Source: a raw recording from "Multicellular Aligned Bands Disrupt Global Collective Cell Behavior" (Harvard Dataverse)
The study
The authors confine primary pig aortic valve interstitial cells to printed circular collagen islands, nominally 400 µm across, on polyacrylamide gels of about 20 kPa, and follow how the cells organise and behave as a group. Other experiments image islands daily, or deplete calcium with EDTA.

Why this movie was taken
It is one of several 24 h time-lapses of untreated islands, collected to follow cells between daily images. The authors' file name calls this island 'not confluent'. Cell type is inferred from the paper. Grey is phase contrast; red is the authors' overlay, inferred to be propidium iodide (nuclei of dead cells), applied at the start. Red brightness is uncalibrated and changes across the whole experiment, so fading does not show recovery or clearance. There are 50 frames; 30 min per frame (about 24.5 h) and about 1 µm per pixel are inferred, not recorded. Culture age at the start is unknown; no stimulus is recorded. The crop follows the island, so drift of the whole island cannot be judged; black margins are outside the camera field. Abrupt whole-frame focus or shading changes are artefacts. Grey was divided by each frame's median.

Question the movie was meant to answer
How do the shape, arrangement, movement and survival of cells on a confined island change, if at all, over about a day?

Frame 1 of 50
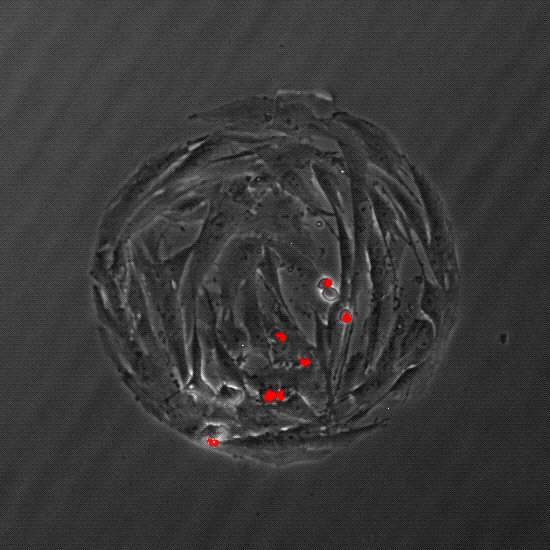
Valve interstitial cells are the fibroblast-like cells that maintain aortic valve matrix. They adhere to collagen through integrins, pull on it with actomyosin stress fibres, and can become strongly contractile myofibroblasts on stiff substrates. Here the printed collagen disc gives them a place to grip, while the bare gel around it offers little adhesion, so the boundary confines a group that pulls on the gel and on its neighbours. The movie asks whether that group holds its arrangement, rearranges or loses cells over a day without any added stimulus.

At the start, spread, spindle-shaped cells already cover most of the disc. Those at the rim lie along its circumference, as contractile cells often do at an adhesive edge, whereas interior cells run more lengthwise and bend into arches, so alignment is not uniform. Thin, broad cell areas between the spindles make true gaps hard to tell from flat lamellae, though the authors call the island not confluent. At one place a small straight-edged protrusion extends past the circle; its straight outline suggests an irregularity of the print or gel rather than a lamella.

Propidium iodide, which enters only cells with ruptured membranes, marks a handful of nuclei in the interior and one at the rim. Some sit with rounded, phase-bright bodies, probably detaching dead cells. These deaths predate the movie; their cause is unknown.

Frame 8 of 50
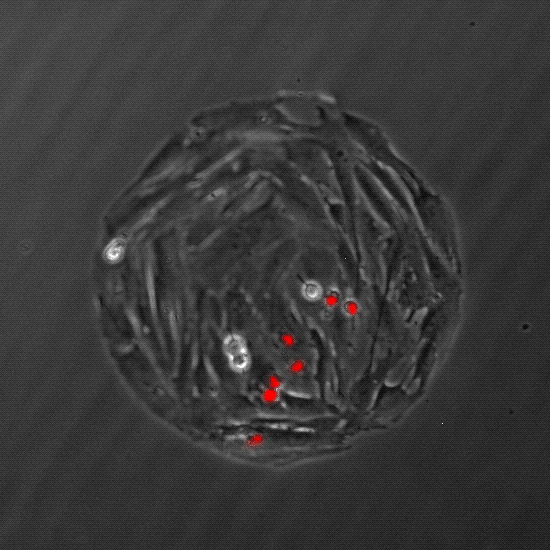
The cells keep rearranging within a stable boundary, so confinement limits the group's spread without freezing it. Over roughly 3.5 h, the central arch gives way to differently angled cells, and spindles on one side become more parallel, though softer focus hides some edges. Rim cells stay circumferential and the straight-edged protrusion does not move. The dead nucleus at the rim shifts along the boundary, while the central PI-positive body swings around its unlabelled partner and separates from it; living neighbours are probably dragging this passive debris.

Some cells now round up, giving up much of their spread contact. One has done so at the rim by frame 5 and stays round through frame 8. An interior figure-eight pair, absent in frame 7, resembles a cell in cytokinesis, but apoptotic blebbing is possible until daughters respread. Both lack PI, so their membranes appear intact, which does not exclude early apoptosis. The seven PI spots persist, with no clear new death.

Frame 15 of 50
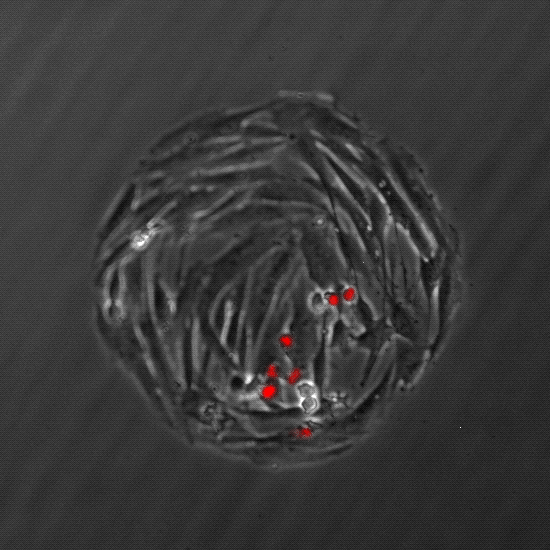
The island is now adding cells: a cluster of apparent divisions occurs over about 3.5 h without added stimulus. The earlier figure-eight pair flattens within an hour, favouring cytokinesis over apoptosis. By frame 13, two more pairs have pinched in the interior; both respread by frame 14, one into slender neighbouring spindles. Between two PI-marked bodies, another cell rounds into a dark mass at frame 13, is a doublet at frame 14 and lies flat at frame 15, so it divides in direct contact with the dead. Near the lower rim, a cell that is spherical from frame 12 becomes a doublet only at frame 15, as expected when a cell loosens its adhesions, rounds for the spindle and cleaves.

Not all rounding ends this way. A smaller cell beside that one breaks into a lumpy cluster, probably apoptotic blebbing, while the rim cell rounded since frame 5 stays bright and moves inward, too long for ordinary mitosis. Neither takes up PI, and the seven dead nuclei remain.

Interior spindles look more closely packed and curve toward the circumferential outer cells, though sharper focus contributes. Newborn cells wedging between neighbours could promote this. The rim's PI-marked nucleus slides farther along the boundary, again suggesting transport by living cells.

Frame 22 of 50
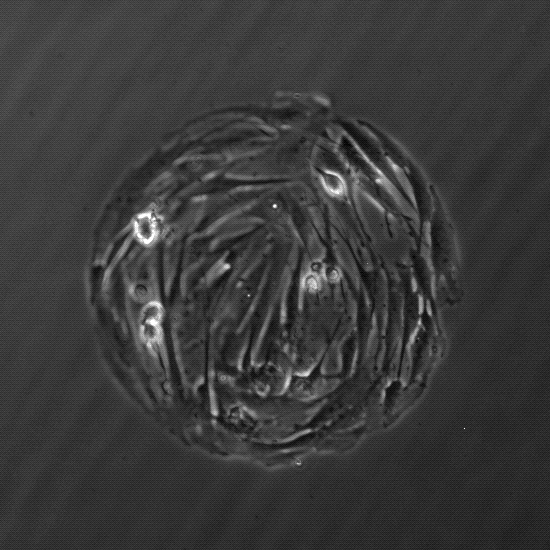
The island keeps turning over its cells, with divisions and deaths overlapping over about 3.5 h. The doublet near the lower rim resolves within an hour, probably by respreading, though loss of a daughter is possible. On the opposite flank a cell rounds, pairs and is no longer round by frame 19. At the outer rim beside the dying cell, another becomes a sphere at frame 17, a doublet at frame 18 and flat at frame 19. Below it a further cell pinches by frame 22, probably cytokinesis, while a teardrop-shaped cell rounds near the top. A cell next to the dying one swells at frame 20 and looks lobed at frame 21, but is a single sphere again at frame 22, so it has not shown cleavage.

PI now marks new remains. A PI-positive round body appears beside the dying rim cell at frame 18; it could be a piece of that cell or another dead one. By frame 19 the cell rounded since frame 5 has fragmented and carries its own small PI spot, supporting slow death with late membrane rupture. All PI then fades together, yet the central dead bodies remain visible in phase, so this is not clearance, and later deaths could go unmarked. Circumferential and arched alignment survives this turnover, suggesting that neighbours and the boundary guide cells as they respread.

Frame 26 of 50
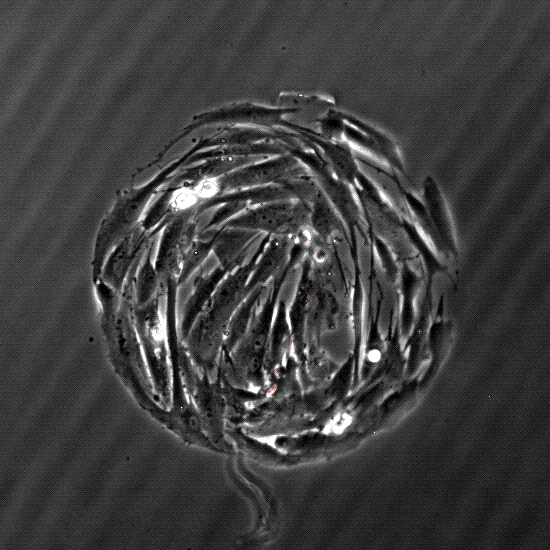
The division cluster continues over about 2 h, adding cells while the outline holds. The lower pinched pair largely flattens within one frame, and the teardrop-shaped cell is replaced by a pair by frame 23, which supports mitosis for both. On the flank opposite the dying cells, a cell near the protrusion rounds at frame 23 and lies drawn out and flat by frame 25; farther along, another rounds at frame 24, forms a doublet at frame 25 and is flat again by frame 26. Near the upper rim one more goes from round to a clear pair between frames 25 and 26. Two others show no clear cleavage: the sphere beside the dying rim cell stays single at frame 23 and is flat at frame 24, and an interior cell that rounds at frame 23 turns lumpy and then disappears, so respreading and loss both remain possible.

The central dead bodies line up and shift tens of micrometres toward the arch's apex, probably dragged by moving neighbours, while their unlabelled partner turns lumpy and is gone by frame 26. PI reappears at frame 26 with sharper focus, confirming that its fading was not clearance; this is no evidence of new deaths. The same refocusing exaggerates the packing of the curved spindles. The wavy strand beyond the rim appears within one frame, too fast for ordinary cell outgrowth.

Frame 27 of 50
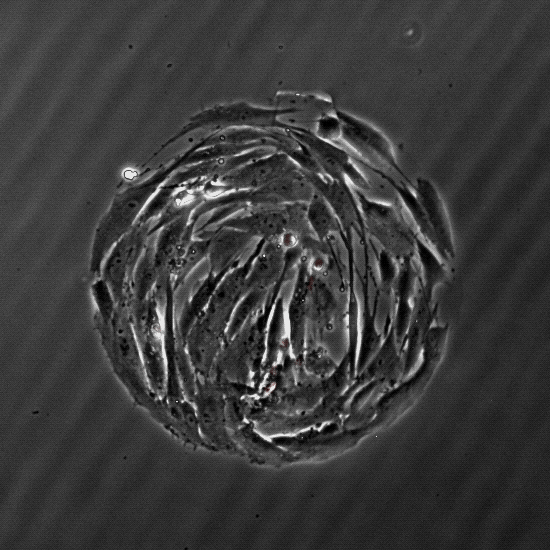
The upper-rim division now completes: within half an hour the round daughters flatten into two narrow, still phase-bright cells lying along the local circumferential grain. They have probably rebuilt their adhesions and stress fibres under the guidance of their neighbours, so division adds cells without breaking the island's alignment.

Two other bright bodies have gone. The lumpy one at the lower rim leaves flat, parallel cells in its place, consistent with respreading but not proof of division. The smooth sphere on the flank leaves no doublet or PI-positive remnant, so detachment is as likely as very rapid respreading. A lumpy, PI-negative body appears on the opposite outer rim; it could be a cell rounding in place or a detached one that settled there. The strand beyond the rim has vanished, which supports loose debris.

The two dead bodies near the arch's apex move about 13 µm farther apart, showing continued local movement among living cells around them. No new PI-positive nucleus is clear.

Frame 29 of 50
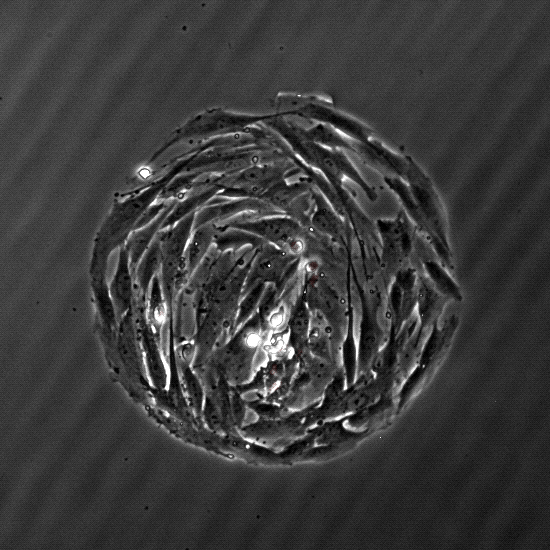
Rounding continues, now close to the island's centre. Within half an hour one spread cell among the lengthwise spindles pulls up into a large, smooth sphere, and half an hour later a small sphere, a second bright body and a lumpy cluster occupy its place. Cleavage, with a neighbour also rounding, could produce this, but so could apoptotic fragmentation. PI does not clearly label the new bodies, so their membranes may still be intact; only respreading or later breakup would decide. The older debris just below does not show that dying cells triggered this.

The upper-rim daughters lose their brightness within half an hour and become hard to distinguish from the arched spindles, supporting completed division. The two dead bodies at the arch's apex come about 10 µm closer, reversing most of their separation, as expected if living cells jostle them. The PI-negative body at the outer rim stays round. The straight-edged protrusion keeps its outline while nearby cells rearrange, as a substrate feature would.

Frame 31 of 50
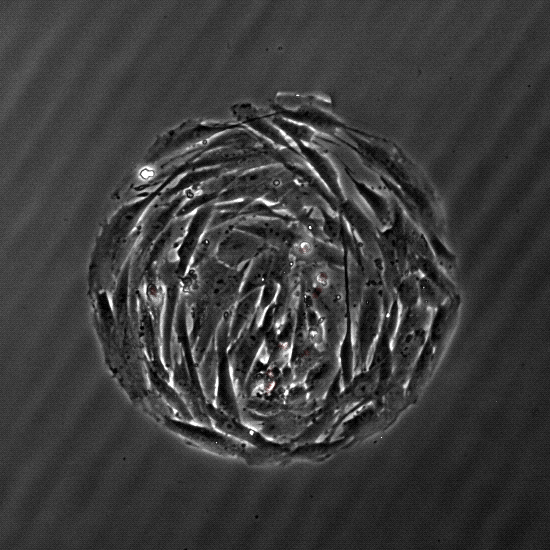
The central cells probably respread, weakening the idea that the whole group was dying. Within half an hour the spheres give way to bright, tapered cell bodies, and by frame 31 narrow spindles follow the lengthwise grain there. Rapid flattening fits mitotic exit and rebuilt adhesions, but I cannot pair daughters, and some rounded cells may have detached. Small remnants and a weak PI speck remain; because the speck was already faintly present in the lumpy cluster at frame 29, it probably marks older debris rather than a new death.

On the flank, a PI-positive body slides roughly 25 µm along the spindles and loses phase brightness. Dark, PI-negative granules near it, already scattered there at frame 29, gather into a tighter cluster by frame 31, as debris swept together by moving cells would. The apex bodies change their spacing by only a few micrometres. The outer-rim body, first seen lumpy and then smooth, is lobed again after about 2 h; late cleavage or blebbing remains possible. The circumferential and arched order persists.

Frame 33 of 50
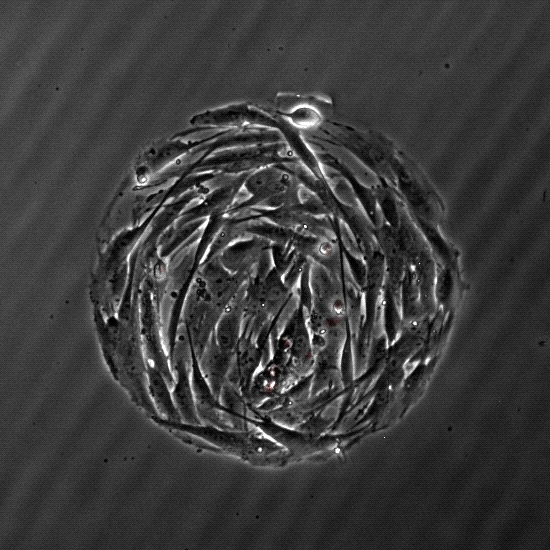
Another rim cell gives up its spread contact. In the last half hour, a cell beside the straight-edged protrusion pulls up into a large oval body with a broad phase halo, still tethered by a tapered tail. It lacks PI, so this may be mitotic rounding held by residual adhesions. Contraction before detachment is also possible, and only cleavage or breakup would decide.

The lobed outer-rim body now looks more like a dying cell: it dims and shrinks to a small sphere beside dark granules, favouring blebbing over cytokinesis, although it remains PI-negative. The dark cluster near the flank persists as loose, PI-negative granules, as debris would.

Living cells keep moving around these remains. Both dead bodies near the arch's apex shift outward, mostly in the last half hour, and the lower one travels with its faint PI neighbour, as if one cell carries both. Interior spindles draw out into longer, thinner processes, some crossing broad cells, while rim cells stay circumferential. No new PI-positive nucleus is clear.

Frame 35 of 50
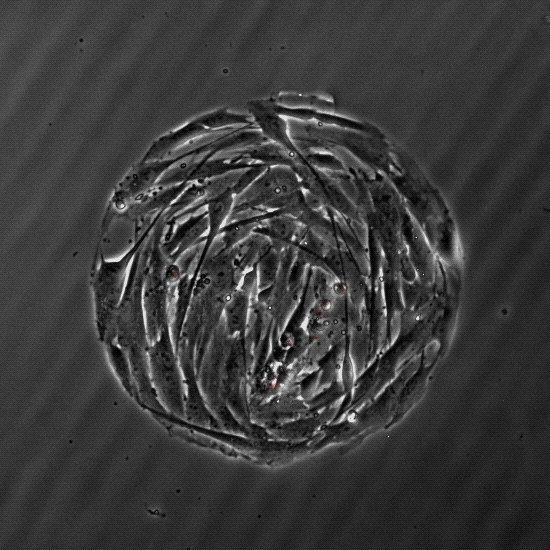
The tethered rim cell was in mitosis, not detaching: within half an hour its oval body becomes two bright lobes joined end to end along the rim. By frame 35 both have flattened, leaving a narrow dark spindle along the circumference. The daughters probably regained their adhesions guided by the boundary, though I cannot trace each one. The straight-edged protrusion is unchanged by this, again favouring a substrate feature.

Beside it, a long cell's thick body slides several tens of micrometres toward the rim, drawing out a thin trailing process across the arch, which shows migration along the cell's own axis.

On one flank, cells pull back and a clear bay opens, bordered by a smooth, concave, phase-bright cell edge. Such edges typically form where actomyosin tension pulls between adhesions, so contraction may be locally exposing substrate.

The small PI-negative outer-rim body slides roughly 30 µm along the boundary toward this bay. Near the arch's apex, the upper dead body approaches the lower one again, and no new PI-positive nucleus is clear.

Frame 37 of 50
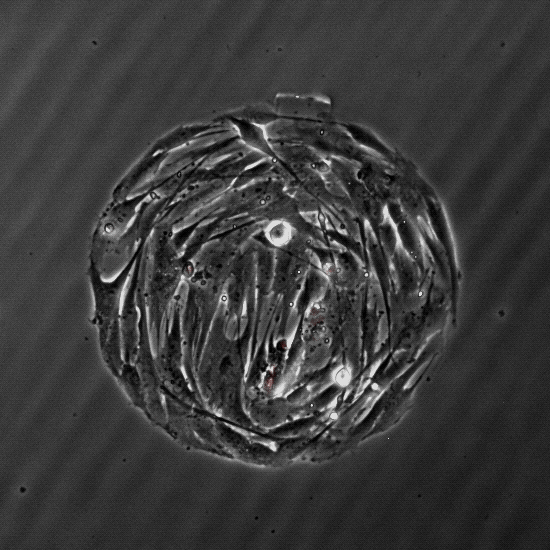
Two more interior cells give up their spread shape, so the division cluster may be continuing. The cell whose long, thin process ran lengthwise beside the dead bodies thickens into a phase-bright oval, then becomes a sphere over about an hour, with its process largely lost from view. Beneath the arch, a flat cell becomes a large sphere only in the last half hour. Neither is clearly PI-positive; smooth rounding fits mitotic entry, when actomyosin cortex tension rises and adhesions weaken, but only cleavage would confirm it.

The flank bay moves as well as deepens: its concave lower edge withdraws nearly 20 µm, while the small body and granules shift in about as far from the opposite side, perhaps carried by an advancing neighbour. The thick-bodied cell near the protrusion shifts inward again, so its rimward migration was not sustained.

The apex dead bodies separate, and the flank one moves inward, as moving neighbours would cause. No new PI-positive nucleus is clear.

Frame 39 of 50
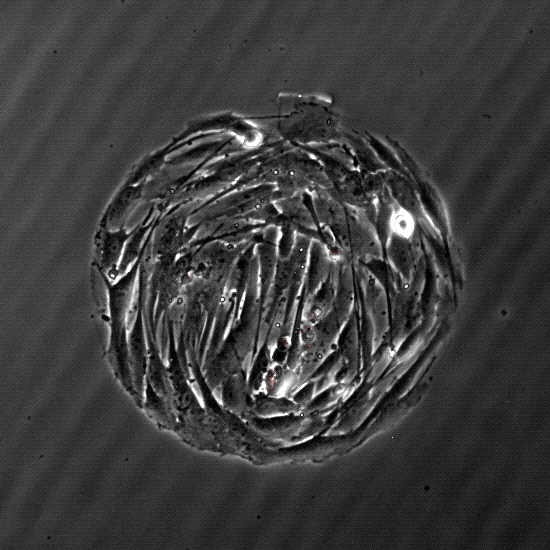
Both rounded interior cells were in mitosis. Each cleaves into a bright pair within half an hour and is flat again by frame 39, leaving small flat cells beneath the arch and narrow profiles among the lower spindles. The division cluster therefore continues, although I cannot trace every daughter.

Two more cells round up. The thick-bodied cell near the protrusion swaps its long process for a sphere, then shrinks to a bright, tapered cap; partly respread daughters or a failing cell are both possible. On the flank opposite the bay, a spread cell becomes a large sphere with pointed ends, probably entering mitosis.

A rim cell next to the protrusion withdraws to a thin strand, opening a notch, while a granular cell spreads into the protrusion's straight-sided base. That suggests misprinted adhesive substrate. A neighbour extends into the bay and narrows it, while the small PI-negative body travels about 40 µm along the rim, probably carried. No new PI-positive nucleus is clear.

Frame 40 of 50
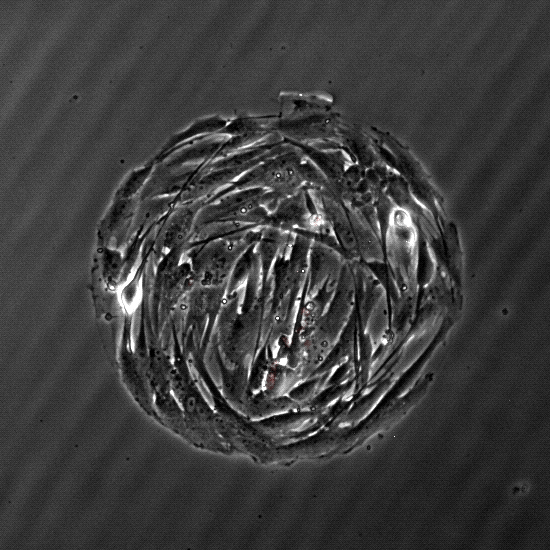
The division cluster continues: the cell that rounded on the flank opposite the bay appears to have cleaved. Within half an hour its single sphere becomes a smaller round body joined end to end with a flatter, phase-bright one, as expected if one daughter respreads first. The pair lies along the neighbouring spindles.

The bright cap near the protrusion is gone, leaving flat cells that largely fill the notch there. This favours respreading, though detachment of a failing cell remains possible. The granular cell withdraws much of its spread area from the protrusion, so its advance was brief.

Beside the bay, a cell thickens into a phase-bright diamond but keeps tapered ends; it may be starting mitotic rounding or simply contracting.

At the arch, a PI-positive body moves roughly 40 µm outward, away from the island's centre, while the dark process leading to it shortens by about half, suggesting that a living cell hauled it as it retracted. No new PI-positive nucleus is clear.

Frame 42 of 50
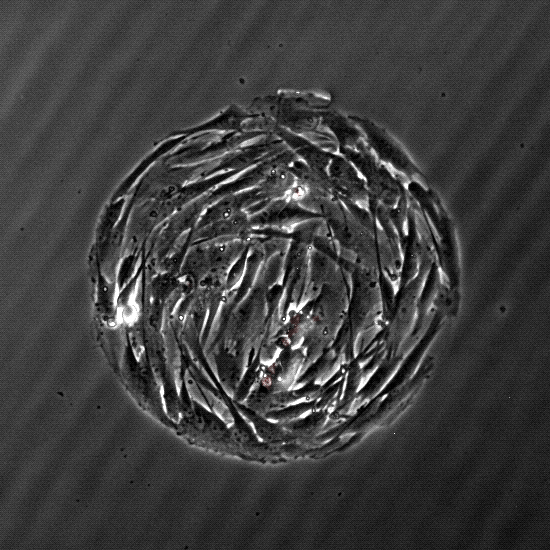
The division cluster continues. The end-to-end pair on the flank opposite the bay flattens within half an hour, leaving spindles that follow the local grain, which supports completed cytokinesis, though I cannot trace each daughter.

Beside the bay, the diamond-shaped cell rounds into a sphere by frame 41, as expected if it entered mitosis. A long, thin process that seemed to run from it across the upper flank is lost at the same time, probably withdrawn. By frame 42 only a smaller bright round body sits there, next to the older PI-negative body; it could be one daughter, with the other already flat, or a shrinking, dying cell.

The PI-positive body at the arch moves roughly 35 µm farther outward with a round partner, then nearly stops. Its dark process is lost in that first half hour, fitting further hauling by a retracting cell. Granular lamella spreads past the rim beside the protrusion in the last half hour, so that edge keeps being probed. No new PI-positive nucleus is clear.

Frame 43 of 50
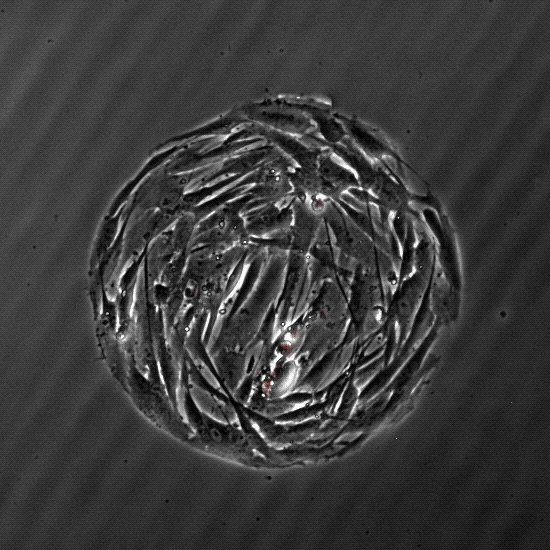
Cells continue to cycle between spread and rounded states. Among the lower interior spindles, a cell that was flat with a faint bright patch thickens within half an hour into a large, smooth, phase-bright oval. It lies against the dead bodies but lacks clear PI itself, so it is probably entering mitosis, with cortical tension rising as its adhesions loosen; contraction or early apoptosis remains possible until it cleaves or breaks up.

Beside the bay, the bright round body is gone while the older PI-negative body remains. Flat spindles occupy its place and no new PI-positive remnant is obvious, which favours a daughter respreading, though I saw no cleavage and detachment would look similar.

The PI-positive body at the arch moves again, by roughly 25 µm, while the lowest dead bodies barely shift, so the traction moving this debris is local. At the protrusion, the granular lamella gives way to a better-defined cell lying along the rim. On the upper flank opposite the bay, a thin process now spans a smooth gap, probably left as a neighbour withdrew.

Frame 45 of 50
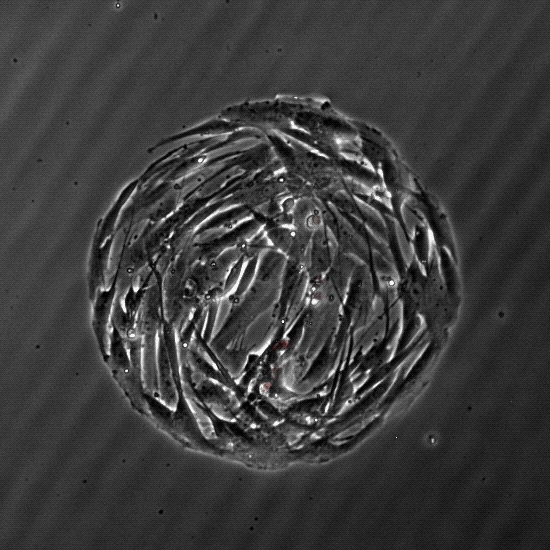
The rounded interior cell regained its spread contact without any cleavage I could see. Within half an hour its bright oval became a broad, low body, and by frame 45 one smooth, curved lamella lies there. That makes my mitotic-entry reading less secure: a passing contraction fits at least as well, since cells that partly lose adhesion can also round outside mitosis (PMC10165398), though a fast division between frames cannot be excluded.

Living cells also pull the string of dead material apart. Two faint PI-positive bodies travel along the lengthwise spindles toward the arch, by roughly 20 and 35 µm in the first half hour and 15–20 µm in the next, while the lower dead bodies barely move. One migrating or retracting cell may carry both. The arch's PI-positive body barely moves at first, then shifts inward about 10 µm.

On the upper bay-side rim, a cell withdraws in the last half hour, leaving a neighbour's tapered process standing free beside a notch. Opposite, a broad, many-pointed cell occupies the flank. These local exchanges leave the circumferential order intact, and no new PI-positive nucleus is clear.

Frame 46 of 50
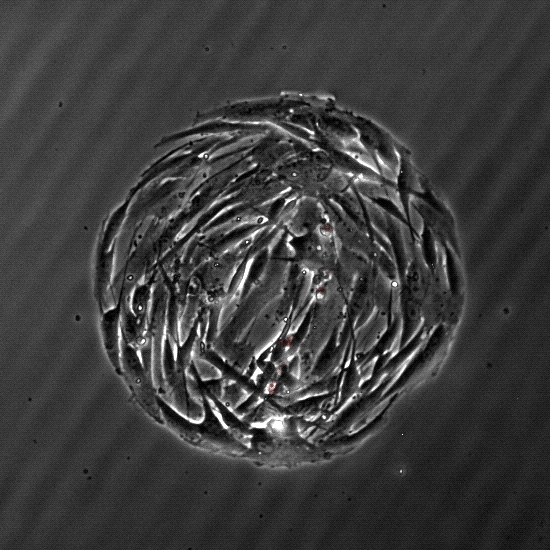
Another cell gives up much of its spread contact, this time just inside the lower rim. Within half an hour it pulls up into a large, phase-bright body with a bright extension along the rim. It lacks clear PI, so it may be entering mitosis, but the cell last seen rounding without visible cleavage warns that contraction could look the same.

That earlier cell does not stay spread: its smooth, curved lamella is gone and narrower profiles occupy the spot, showing how briefly such contact can be held. Below the arch's apex, a dark, pointed cell body appears between concave bright edges, probably a cell shortening under actomyosin tension.

Allowing for a small shift of the whole island, the towed PI-positive pair nearly stops, while the arch's dead body moves inward about 15 µm, so hauling is intermittent. On the upper bay-side rim, the freed cell tip barely advances along the boundary and the notch remains. No new PI-positive nucleus is clear.

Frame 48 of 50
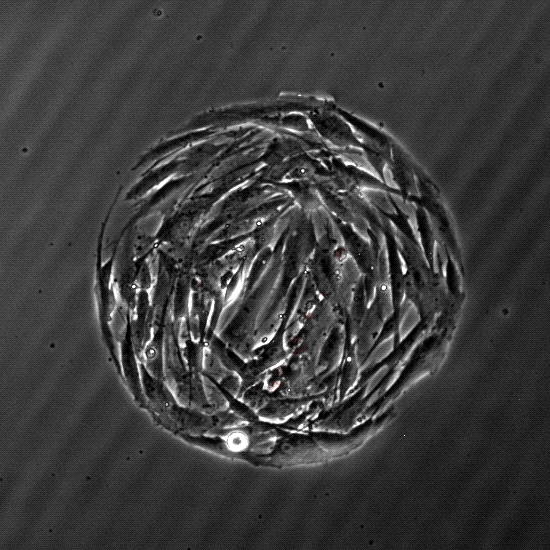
Rounding at the lower rim again proves brief. The large body there flattens within half an hour into narrow, bright-edged profiles without a visible pair, so contraction and unseen cleavage both remain possible. In the next half hour a smooth, PI-negative sphere appears roughly 45 µm farther along that rim. It may be another cell entering mitosis, but the same cell moving and rounding again, or one detaching, cannot be excluded.

Below the arch's apex, the dark, pointed body is replaced within half an hour by long spindles fanning from the apex, suggesting that its shortening was also temporary. The towed PI-positive pair now moves back, closing much of the distance to the lower remains, while the arch's dead body continues away from the apex. Living cells therefore move debris both ways along the spindles. On the bay side, the rim cell thins to a slender strand beside a wider gap. Faint PI returning on the flank probably marks the older dead body there.

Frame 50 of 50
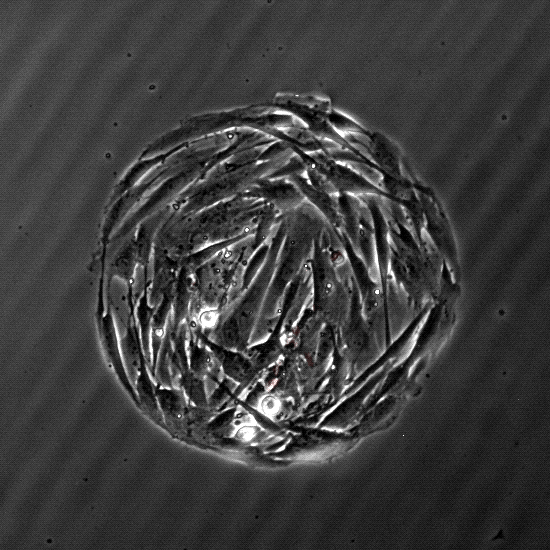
The lower-rim sphere was probably in mitosis rather than detaching: it becomes a tight pair within half an hour, then a broad, flattening body remains there. A larger PI-negative sphere now sits roughly 40 µm inward. Its size favours another cell rounding over a displaced daughter. In the interior near the flank, a slender cell pulls up through a teardrop into a sphere, suggesting mitotic entry, though its fate is unseen. A small round body amid the dead string has PI beside it, so it could be debris or a dying cell.

On the upper bay-side rim, neighbours close the gap within an hour, and a granular cell again spreads into the protrusion, supporting adhesive substrate there.

Over about a day, the island thus keeps its circular outline and broadly circumferential, arched order while members divide, migrate, retract and occasionally die. Boundary and neighbour guidance probably sustain that order. Net growth cannot be counted, and fading PI leaves late deaths uncertain.

